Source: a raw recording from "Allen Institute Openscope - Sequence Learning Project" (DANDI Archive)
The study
Head-fixed mice on a running wheel passively watch three 2 s natural movie clips (A, B, C; greyscale close-ups of mice and their surroundings) while a two-photon microscope images four visual cortical areas at two depths each. Random-order sessions come before and after training sessions, in which A-B-C repeats for 50 min, then 20 min of random order.

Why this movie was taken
It is one of many recordings made to ask whether cortical neurons come to predict a learned sequence, and not chosen for its content. Awake male mouse 680787 (101 days; Cux2-CreERT2;Camk2a-tTA;Ai93) has one earlier training session on record. The plane is anteromedial visual cortex (AM), 265 µm deep; GCaMP6f in upper-layer excitatory neurons brightens when a cell fires. Left: fluorescence. Right: the same field as dF/F over each pixel's median in this clip, 0% black to +22% white; flickering speckle is noise. Excerpt of 59.26 s, 19 min into the session, repeats 195-205 of 500; 142 frames about 0.42 s apart, each averaging 4 raw frames, motion-corrected and smoothed. Pixels 1.19 µm. The clip starts during B; then C begins at 0.8 s, A at 2.8 s, B at 4.8 s, and so on every 2 s. Recorded running speed is 0 cm/s throughout.

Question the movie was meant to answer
Do any cells in AM change brightness during the clip, and if so, where, when, and with any relation to the A-B-C sequence?

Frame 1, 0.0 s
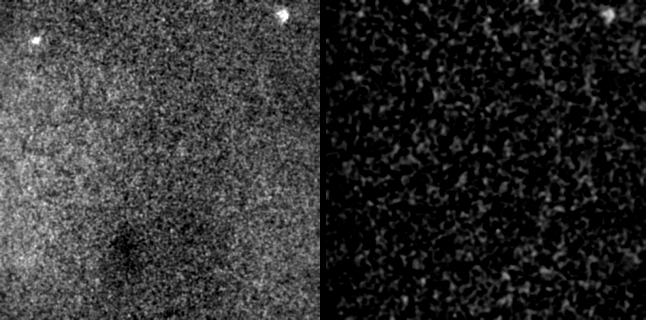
This plane of anteromedial visual cortex, a higher visual area, holds upper-layer excitatory neurons embedded in a neuropil of fine dendrites and axons. Visual drive arrives from primary visual cortex and other areas, while local inhibition, feedback and arousal shape which neurons fire. Spikes open voltage-gated calcium channels. The calcium binds GCaMP6f, which brightens quickly and then fades over several hundred milliseconds, so each frame pools recent spiking. Upper-layer firing is typically sparse. The experiment asks whether repeating A-B-C lets neurons tie their firing to a particular clip, or even anticipate it; because the order is fixed here, a response locked to one clip would not by itself prove prediction.

Clip B is ending, the mouse is still, and the population looks mostly quiet. Two compact, probably somatic sources outshine the diffuse neuropil. One, near a corner of the field, is also above its own clip median in dF/F, so it has probably fired recently. The other is bright without a clear dF/F rise, which fits a high resting signal from strong expression or calcium loading. The remaining dF/F speckle shows no convincing cell. The dark patch in the neuropil may be the shadow of an overlying blood vessel. One frame cannot link any activity to B.

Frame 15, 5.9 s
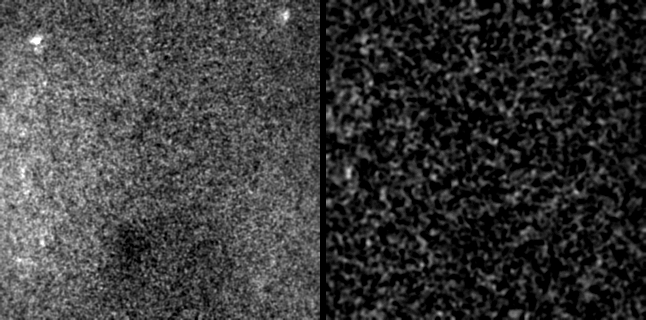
Activity passes through a few scattered neurons, then becomes more diffuse. The corner cell loses its dF/F signal by 0.8 s but stays visible, so its calcium is probably clearing after recent firing, as suspected. Another compact source, near the edge of the field, is dark at 0.4 s, brightest at 0.8 s, weaker at 1.3 s and nearly gone by 2.1 s. Each frame pools 0.42 s and C starts at 0.8 s, so its spikes fell around the B-to-C switch: an early response to C and firing at the end of B are both possible. A small central source appears during C (2.1 s), but is strongest 0.6 s into A (3.4 s), where it looks ring-like, as a soma with a dark nucleus would. It is weak by 3.8 s, so it probably added spikes across the C-to-A switch.

By 5.9 s, about 1 s into B, the neuropil is raised broadly, most strongly along one side, where a small spot and several puncta stand out. Shared synaptic drive from B or an arousal change could do this, even without running. Each pairing with a clip has been seen once, so none shows sequence tuning.

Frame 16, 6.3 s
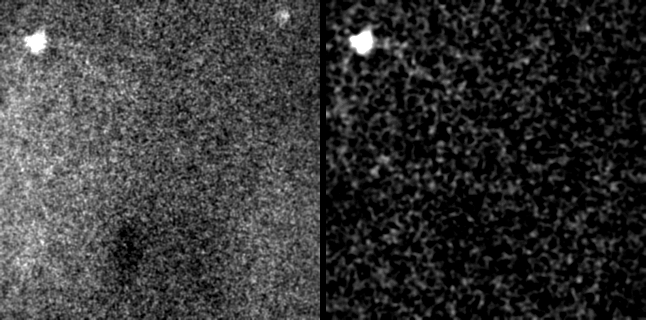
One neuron fires strongly, probably in a burst of spikes, while its neighbours stay quiet. The cell, already one of the two bright resting sources, goes from near its median to beyond the 22% dF/F ceiling within a single 0.42 s step, a rise that fits GCaMP6f following a fast calcium influx. Its bright outline is angular, and probably includes the soma and the bases of its dendrites, widened by smoothing and saturation. A depth shift is unlikely, because the other bright source and the surrounding neuropil do not rise with it.

The broad neuropil signal has weakened and the small spot at 5.9 s is gone, so that earlier activity was brief or partly noise.

The burst comes about 1.5 s into B, too late for a simple response to B's onset and about 0.5 s before C. A feature late in B, spontaneous firing or anticipation of C could each explain it. Later repeats will show whether it returns at this phase.

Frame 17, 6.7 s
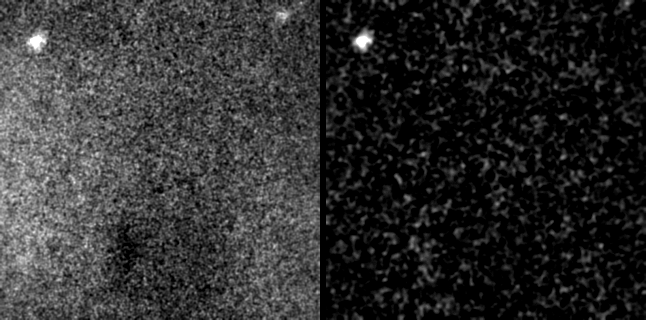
The neuron's firing eases from its peak and the cell clears part of its calcium. Its signal has fallen at the edges within one 0.42 s step, so that the area above the 22% ceiling shrinks to about a quarter, while the core stays above it. Such a quick fall fits GCaMP6f after a dense volley: pumps and exchangers remove calcium from the cytosol and the indicator releases what it had bound. The core is still far above rest, and a few late spikes could keep it there, so one step down does not show that the burst is over. The angular outline has shrunk to a compact core with a dimmer rim, probably the soma. Thin processes generally clear calcium faster, but the dF/F ceiling had also exaggerated the cell's width.

No neighbour has taken up the activity, and the surrounding neuropil has quietened further, so this one cell's firing has not visibly spread.

The decline starts before C begins at 6.8 s. That argues against firing that builds steadily up to C, but a brief anticipatory burst, a feature late in B or spontaneous firing all remain possible.

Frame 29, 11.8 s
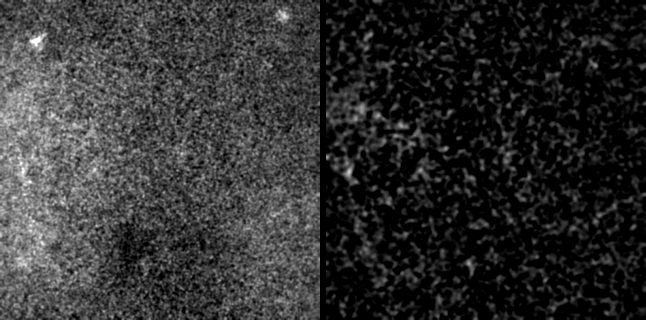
The bursting neuron fires a second time during C. Its calcium holds above the ceiling at 7.1 and 7.6 s, then at 8.0 s, 1.2 s into C, the saturated area more than doubles within one step, almost regaining its first extent. GCaMP6f alone can only fade, so this rise needs a fresh volley of spikes. The core stays above the ceiling until about 9.2 s, is faint by 10.1 s and is gone by 10.5 to 10.9 s. Firing in late B and again in mid-C fits neither a brief anticipatory burst nor a clean response to one clip.

A second, weaker cell beside the other resting source lights up in C (7.6 to 8.0 s), peaks at the C-to-A switch (8.8 s) and has faded by 10.1 s.

At 11.8 s, about 1 s into B, the neuropil rises along the same side as at 5.9 s, and the small spot there returns at the same place. Two cycles are weak evidence, but a repeated local source favours drive from B over a general change of state. The bursting cell also brightens slightly. The tissue as a whole does not shift, so this is probably a weak calcium rise in the same cell rather than movement.

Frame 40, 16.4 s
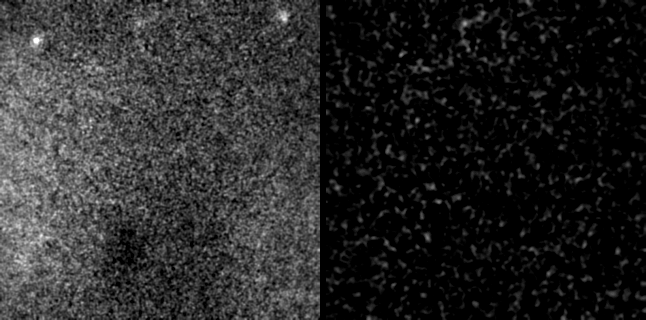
The population falls back to sparse, brief activity, and the strong burst does not repeat. The puncta along one side stay raised through 12.2 and 12.6 s, late in B, and have faded by 13.4 s, so whatever excites them outlasts the broader neuropil rise but not the clip by much.

One cycle after the burst, the neuron that fired then shows only a small rise in mid to late B (11.8 to 12.2 s), about three times the noise, and nothing clear through C. If B drives this cell, the drive was this time near threshold, enough for perhaps a few spikes; a chance fluctuation cannot be excluded. The other resting cell stays at its median.

A small central source lights up 0.2 to 0.6 s into C (13.0 and 13.4 s) and is gone by 14.3 s. It lies at the site that was active from C into A at 2.1 to 3.8 s, so it is probably the same cell, firing this time early in C. A faint source near the edge appears late in A (16.4 s), at the site that fired around the B-to-C switch at 0.8 s. It is weak, but the matching position makes a few spikes in that cell more likely than noise.

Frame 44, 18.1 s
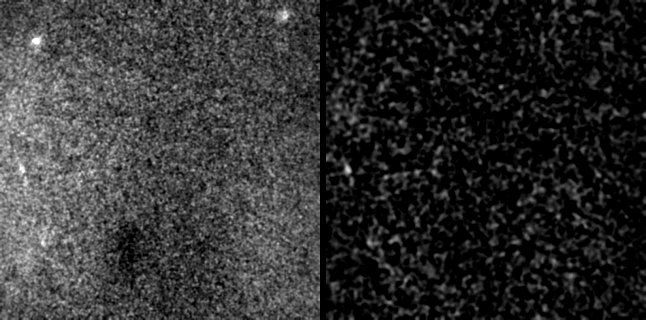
Neuropil activity returns in mid-B for the third cycle running, the clearest link to the sequence so far. The population stays quiet from late A through B's onset and the first 0.9 s of B (17.7 s). By 18.1 s, 1.3 s into B, dF/F has risen across much of the plane within one 0.42 s step, and about twice as much along the same side as elsewhere. Earlier rises came about 1 s into B, so a feature within the clip, rather than its onset, probably drives shared synaptic input and calcium entry in many fine processes.

A small elongated source with a short tail brightens on that side, at the same place as the spots of 5.9 and 11.8 to 12.6 s; it could be a dendrite or part of a cell. Stray light from a bright scene would not favour one side or light up this local source. Neither resting cell clearly joins in.

The faint late-A source at the edge is gone by 16.8 s, so any firing there was brief. With fixed order, locking to B does not show prediction.

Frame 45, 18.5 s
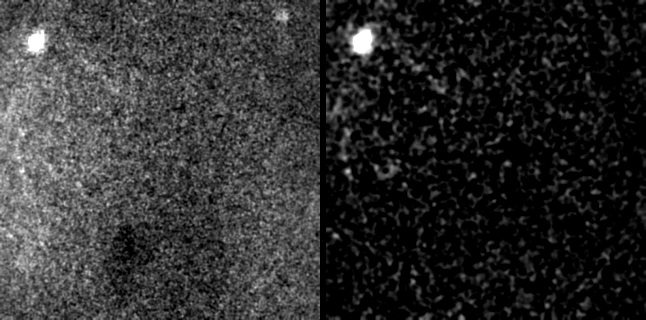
The neuron that burst at 6.3 s fires strongly again late in B. Its dF/F jumps from near the median to beyond the 22% ceiling within one 0.42 s step, fitting a burst of spikes and rapid calcium influx. The compact shape suggests a soma, perhaps with dendrite bases. The other resting cell stays quiet, so neither a whole-field brightening nor a general recruitment explains it.

This rise appears 1.7 s into B, before C begins at 18.8 s, close to the earlier phase (1.5 s). The cell has now burst late in two of three Bs and rose weakly in the one between. A late-B feature could drive it unreliably, with inhibition or brain state setting whether it reaches threshold; anticipation of C remains possible.

Both bursts follow the mid-B neuropil rise by one frame, and the weak response came with the second cycle's rise, hinting at shared input. The neuropil is now weaker except along the same side, and the elongated source has faded to a small spot.

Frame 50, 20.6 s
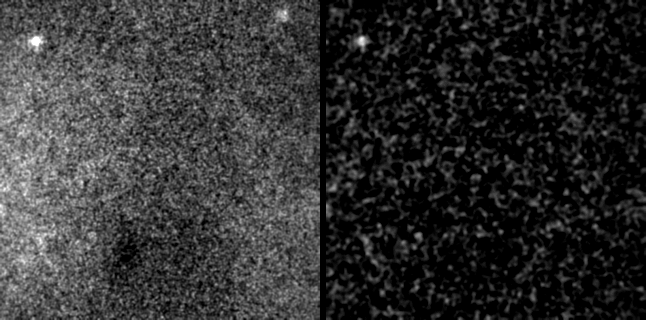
The neuron that fired in late B clears most of its calcium as C plays, then holds a small remainder. Its area above the ceiling shrinks steadily at 18.9 and 19.3 s and is down to a few pixels by 19.8 s. From 19.8 to 20.6 s the fall almost stops: a small core stays just below the ceiling up to the end of C. GCaMP6f should have kept fading over that 0.8 s, so a few further spikes in C probably held it up. The first burst kept the cell above the ceiling for about 3 s, with a strong second volley in mid-C; this one does so for about 1.3 s, with no such volley. Firing into C is therefore graded from one cycle to the next rather than a fixed part of this cell's response.

The neuropil signal along the side is mostly gone by 18.9 s, so this shared activity again ends close to the end of B. The other resting cell stays near its median. The small central source does not return during C, weakening the suggested C preference.

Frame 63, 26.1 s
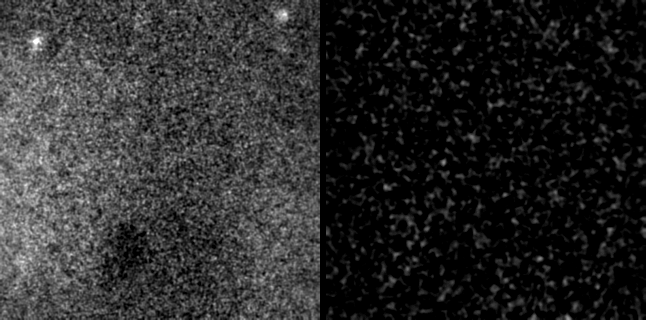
The neuron that fired in late B at 18.5 s does not fire again, but a cell near the edge of the field does, exactly around the B-to-C switch. The first cell's calcium is back at baseline by 21.4 s, and it stays near its median through late B and early C, so it has now burst in two of four cycles. The edge cell is dark at 24.4 s, compact and bright at 24.8 s as C begins, about half as bright at 25.2 s and gone by 25.6 s, which fits a few spikes and GCaMP6f decay. It is the same site that fired at this switch at 0.8 s, so it has done so twice, though not at the switches between. An early response to C, or firing at the end of B, is possible but unreliable.

Broad neuropil hardly rises in B this time, yet the puncta along one side are raised again at 24.0 and 24.4 s, 1.1 to 1.6 s into B, for the fourth cycle running. The neighbour of the other resting cell is weakly raised at the same moment. The local mid-B drive is therefore still present, while the bursting neuron stays below threshold; inhibition, adaptation or brain state could decide that.

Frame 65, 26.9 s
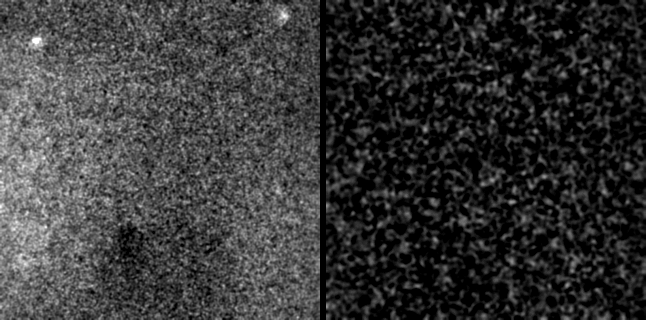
The neuropil signal rises weakly and broadly around the C-to-A transition, but no neuron visibly fires. From a quiet state 1.3 s into C, dF/F speckle is slightly denser by 26.5 s and much denser across most of the plane at 26.9 s, just after A begins at 26.8 s. Each frame pools 0.42 s, so the main step fits an early response to A, with some rise possibly starting at the end of C.

Weak synaptic input spread over many dendrites and axons, or a shift in arousal without running, could do this. Unlike the mid-B rises, it is not confined to one side and brings no local source. It is larger in bright neuropil than in the probable vessel shadow, as expected if GCaMP6f fluorescence itself changes. Both resting cells stay near their medians in dF/F, which gives no sign of recruited spiking.

Smaller steps up across this transition came in two of the four earlier cycles (near 3 and 9 s) and were absent in the other two. Light leaking from the screen would repeat every cycle, so a variable neural or state-dependent change fits better. Broad rises are thus not exclusive to mid-B.

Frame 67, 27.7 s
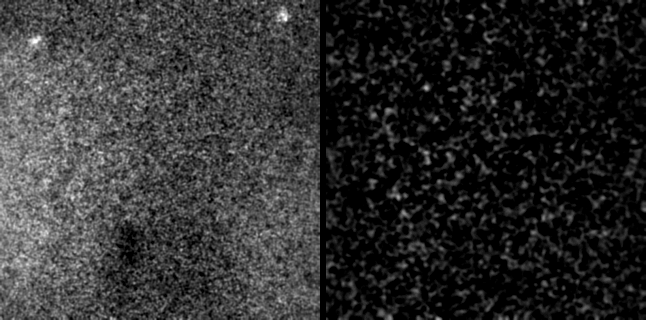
The population settles back to quiet as A plays, and the weak neuropil rise fades without visibly recruiting a neuron. Raised dF/F thins from 26.9 to 27.3 s and is sparser still at 27.7 s, 0.9 s into A. The rise therefore lasted roughly a second and did not build with A. If the signal was neural, a short wave of synaptic input at A's opening, whose calcium then cleared, fits better than a lasting arousal change.

Both resting cells stay near their medians in dF/F, and the few brighter puncta do not persist from frame to frame, so they are probably noise. The cell that burst in late B looks more elongated at 27.7 s without a dF/F rise. The tissue as a whole stays in place, so this single-frame change is probably photon noise, and it says nothing about firing.

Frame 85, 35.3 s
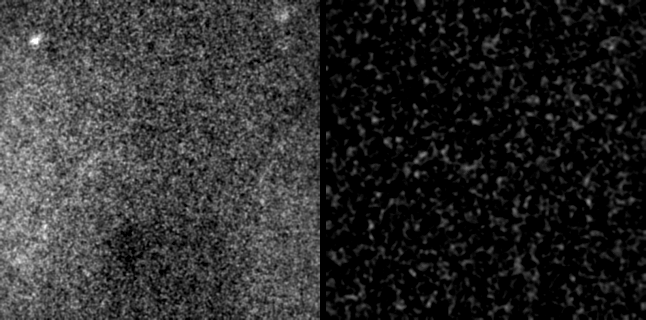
The population stays mostly silent for another cycle, and neither the late-B burst nor the mid-B rise of the side puncta is seen. At 30.3 s, 1.4 s into B, the plane is already quiet, and it reaches its lowest level early in C (31.1 s). The neuron that burst earlier shows no dF/F rise at any point in this B or the C that follows. It has now burst in two of five cycles, and the local mid-B drive, present in the first four, has failed with it, so the input itself may have weakened through adaptation, inhibition or a change of state.

Neuropil then climbs broadly across the C-to-A switch, is highest 0.4 to 0.8 s into A (33.2 and 33.6 s), and has thinned by 34.5 s. A similar rise came with the switch at 26.9 s. It favours neither side and is about as large in the vessel shadow as in bright neuropil, so out-of-focus fluorescence or an optical change could contribute.

A faint curved patch near one edge (34.0 s) and a faint ring near the other resting cell (35.3 s) could be somata with dark, indicator-poor nuclei, but both barely exceed noise.

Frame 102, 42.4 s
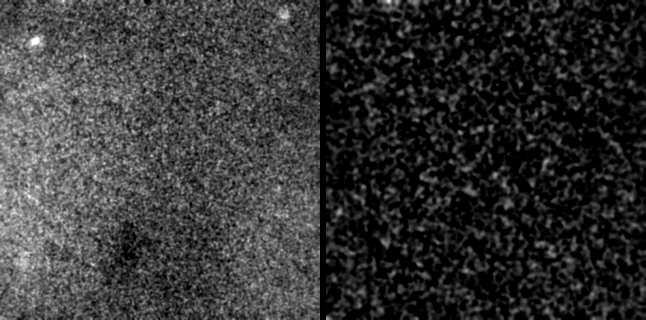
One neuron beside the resting cell that has not burst fires, probably several spikes, in B. The faint ring I treated as barely above noise at 35.3 s, 0.5 s into B, grows to a compact source that peaks at 36.1 s, 1.3 s into the clip, is weaker at 36.6 s, and is gone by 37.8 s. The ring was therefore probably this cell's soma, its dark nucleus outlined by GCaMP6f in the cytoplasm. It lies at the site active from C into A at 7.6 to 9.7 s and weakly in B at 24.0 s, so its firing is not tied to one clip.

The neuron that burst in late B stays silent, so it has burst in two of six completed Bs; in the seventh, 1.6 s in, it has not fired. The side puncta also stay at rest in both Bs.

Neuropil drops sharply in late B (36.6 s), steps up across the C-to-A switch (39.1 to 39.9 s) and is high in late B at 42.4 s. Opposite levels at similar B phases argue against steady drive from B, and changes within one frame are too fast for slow drift alone; brief, variable shared input fits better. A small source at the field's edge at 42.4 s could be a cell or a motion-correction border effect.

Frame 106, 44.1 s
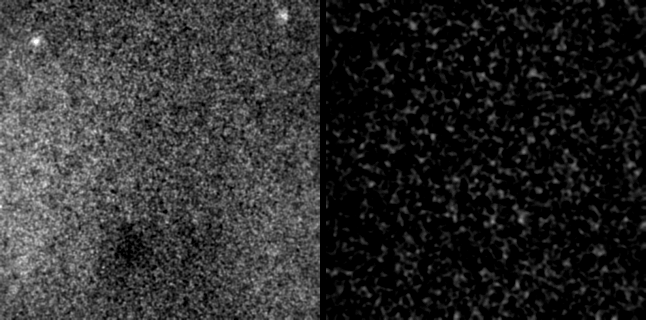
A small source far from the two resting cells switches on during C. It appears as a sharp point 0.5 s into the clip (43.3 s), is broader and dimmer at 43.7 s, and is gone by 44.1 s. It rises at the same place in both fluorescence and dF/F across two frames, so it is probably a brief calcium transient. Its small size suggests a dendrite, an axon or the edge of a soma. Its timing could reflect C, but a single event cannot show tuning.

The neuron that burst in late B shows no dF/F rise through the end of B or into C, so it has now burst in two of seven completed Bs. Neuropil activity changes little at first, then is clearly sparser by 44.1 s, so the dense late-B signal fades without recruiting either resting cell.

The edge source at 42.4 s is gone one frame later, which favours a border effect. A faint patch at 43.7 s lies away from the central source seen earlier, which stays at rest, so it does not bear on that cell's preference for C.

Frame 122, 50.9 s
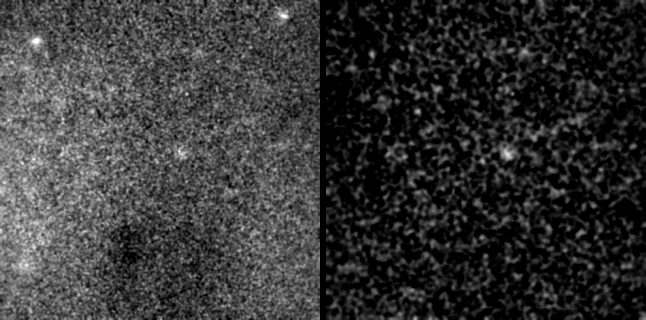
A small cell near the centre of the plane probably fires around the C-to-A transition. It is absent up to 50.4 s, late in C, then compact and bright in both fluorescence and dF/F at 50.9 s, just after A begins at 50.8 s. The frame pools 0.42 s, so its spikes could be an early response to A or come at the very end of C. It lies at the site that was strongest in early A at 3.4 s, although it fired early in C at 13.0 s and most cycles lacked it. An unreliable response around this switch and spontaneous firing both fit. A weaker patch in another part of the plane brightens at the same moment.

Neuropil fluctuates in separate short waves: a modest rise in mid-B (47.9 s), another early in C (49.2 to 49.6 s) that is over by 50.0 s, and a new one at 50.9 s. The last repeats the phase of the rise at 26.9 s, which suggests shared input around this transition.

The late-B neuron shows no dF/F rise through this B, so it has probably burst in two of eight completed Bs.

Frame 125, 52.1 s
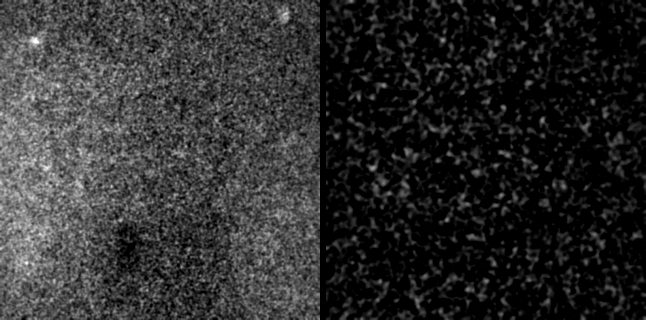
The small central cell stops firing strongly and clears its calcium as A plays. Its dF/F drops almost into the noise by 51.3 s, one frame after the peak, which fits a few spikes around the switch from C to A and fast clearance from a small structure. A weak patch returns at the same place in dF/F and fluorescence at 51.7 s, 0.9 s into A, and is gone by 52.1 s. That could be an extra spike or two, but it barely exceeds noise. The weaker patch that brightened alongside it does not persist, so it was probably noise or a very brief event.

The neuropil signal stays broad until 51.7 s and is clearly thinner by 52.1 s, 1.3 s into A. It resembles the rise and fade around the C-to-A transition at 26.5 to 27.7 s. The cycles between them also stepped up at this switch, strongly near 33 and 39 s and weakly near 45 s, so it recurs in most cycles, with an amplitude that varies. An unreliable shared response to A's opening is therefore plausible, or anticipation of it. Neither resting cell shows a dF/F rise, so this activity again recruits no visible burst.

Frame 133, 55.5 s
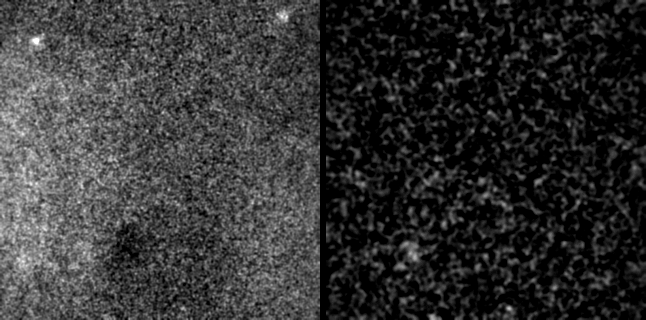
One neuron next to a resting cell probably fires a few spikes early in B. Absent late in A, it appears 0.6 s into B (53.4 s) in both fluorescence and dF/F, broadens at 53.8 s, and is almost gone by 54.2 s. It is the neighbour that fired during B around 36 s and weakly at 24.0 s. A weak, unreliable B response is therefore possible in three of nine Bs, although the same site was also active from C into A at 7.6 to 9.7 s.

The neuropil is quiet early in B, then rises modestly and broadly by 54.2 s, 1.4 s into the clip. Of the side puncta that marked the first four Bs, only one is briefly raised. The signal thins by 55.1 s but rises again 0.7 s into C, so B is not its only trigger; fluctuating shared input fits. A diffuse patch beside the probable vessel shadow at 55.5 s could be an out-of-focus soma or dendrites, but is seen for one frame only.

The late-B neuron shows no dF/F rise at 54.2 or 55.1 s, so it has probably burst in two of nine completed Bs.

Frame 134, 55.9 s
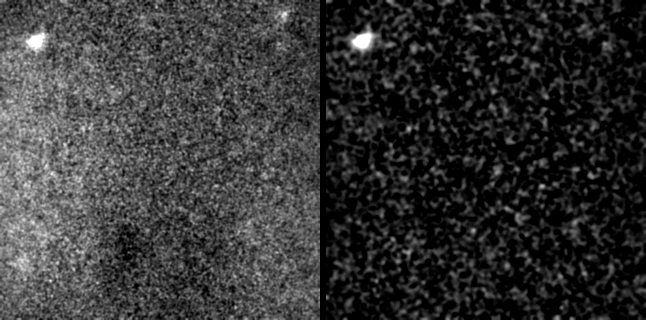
One neuron fires a strong burst in the middle of C, when its earlier bursts began late in B. From its position and angular outline it is the same cell. Its dF/F goes from no rise at 55.5 s to beyond the 22% ceiling one frame later, 1.1 s into C, and its fluorescence brightens at the same place. A fast calcium influx from several closely spaced spikes fits this jump. The other resting cell shows no dF/F rise and the neuropil hardly changes with the burst, which argues against a depth shift or stray light.

The cell was still quiet 0.7 s into C, so this is not a delayed trace of late-B firing, and anticipation of C cannot explain it. The phase is not new, however: the second volley of its first burst came at 8.0 s, 1.2 s into C. A feature in mid-C may therefore excite this cell too, as unreliably as late B does; spontaneous or state-gated bursting fits as well. The broad neuropil rise came before the burst, but similar rises often brought none. The diffuse patch beside the vessel shadow is gone, so it was brief or noise.

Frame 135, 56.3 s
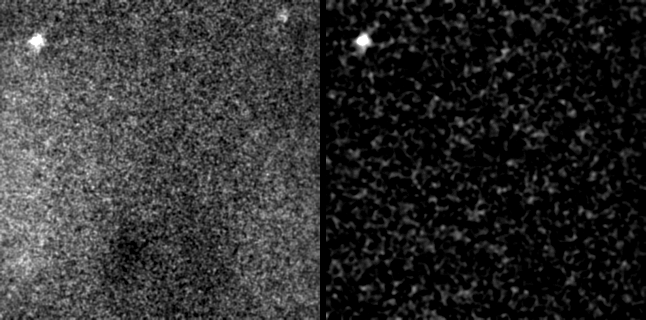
The bursting neuron has passed its peak and is probably starting to clear calcium, 1.5 s into C. Its dF/F outline shrinks within one step from a wide, angular shape to a compact, rounder core, probably the soma, which is still above the 22% ceiling. Fluorescence at the same place shrinks too, which fits calcium leaving the cytosol and GCaMP6f dimming once most spikes have ended. A dim extension on one side could be a proximal dendrite, but it barely exceeds noise.

The same early shrinkage at 6.7 s was followed by a second volley and more than 2 s of high signal, so further spikes cannot be ruled out. The decline begins before A starts at 56.8 s, so A's onset did not cause it, and the firing is not building towards the next clip.

The other resting cell shows no dF/F rise, and the neuropil is sparser. The burst has therefore not visibly recruited other cells in the plane, as with the earlier ones.

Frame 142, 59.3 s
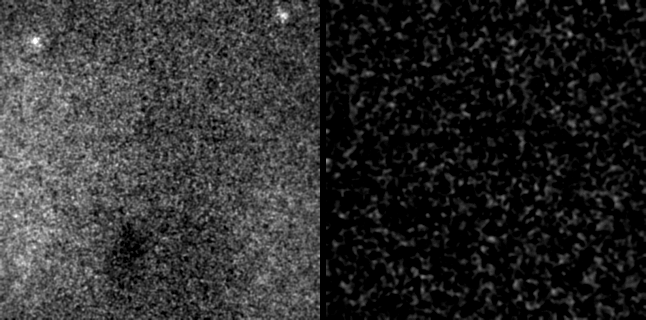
The bursting neuron clears its calcium quickly and the plane returns to rest. Its dF/F falls well below the ceiling by 56.7 s, just before A, leaving a dim core with a short tail that may be a proximal dendrite. Only a trace remains at 57.2 s and none by 58.0 s. A short burst with little later spiking fits this decay, which is much faster than the first burst's, so I find no sign of the extra spikes I left open at 56.3 s. The cell's resting signal persists, and no other cell visibly fires.

Neuropil rises weakly in mid-A (58.0 s), is quietest around B's onset (58.8 s) and is slightly denser at 59.3 s, consistent with fluctuating input.

Over the clip, then, a few AM cells did change brightness. The strongest burst late in two of nine completed Bs, with a second volley in mid-C after the first, and once in mid-C alone. The side puncta rose in mid-B in each of the first four cycles and then nearly stopped, the most regular link to the sequence. Ten repeats in fixed order cannot separate fading B tuning, anticipation and spontaneous firing.

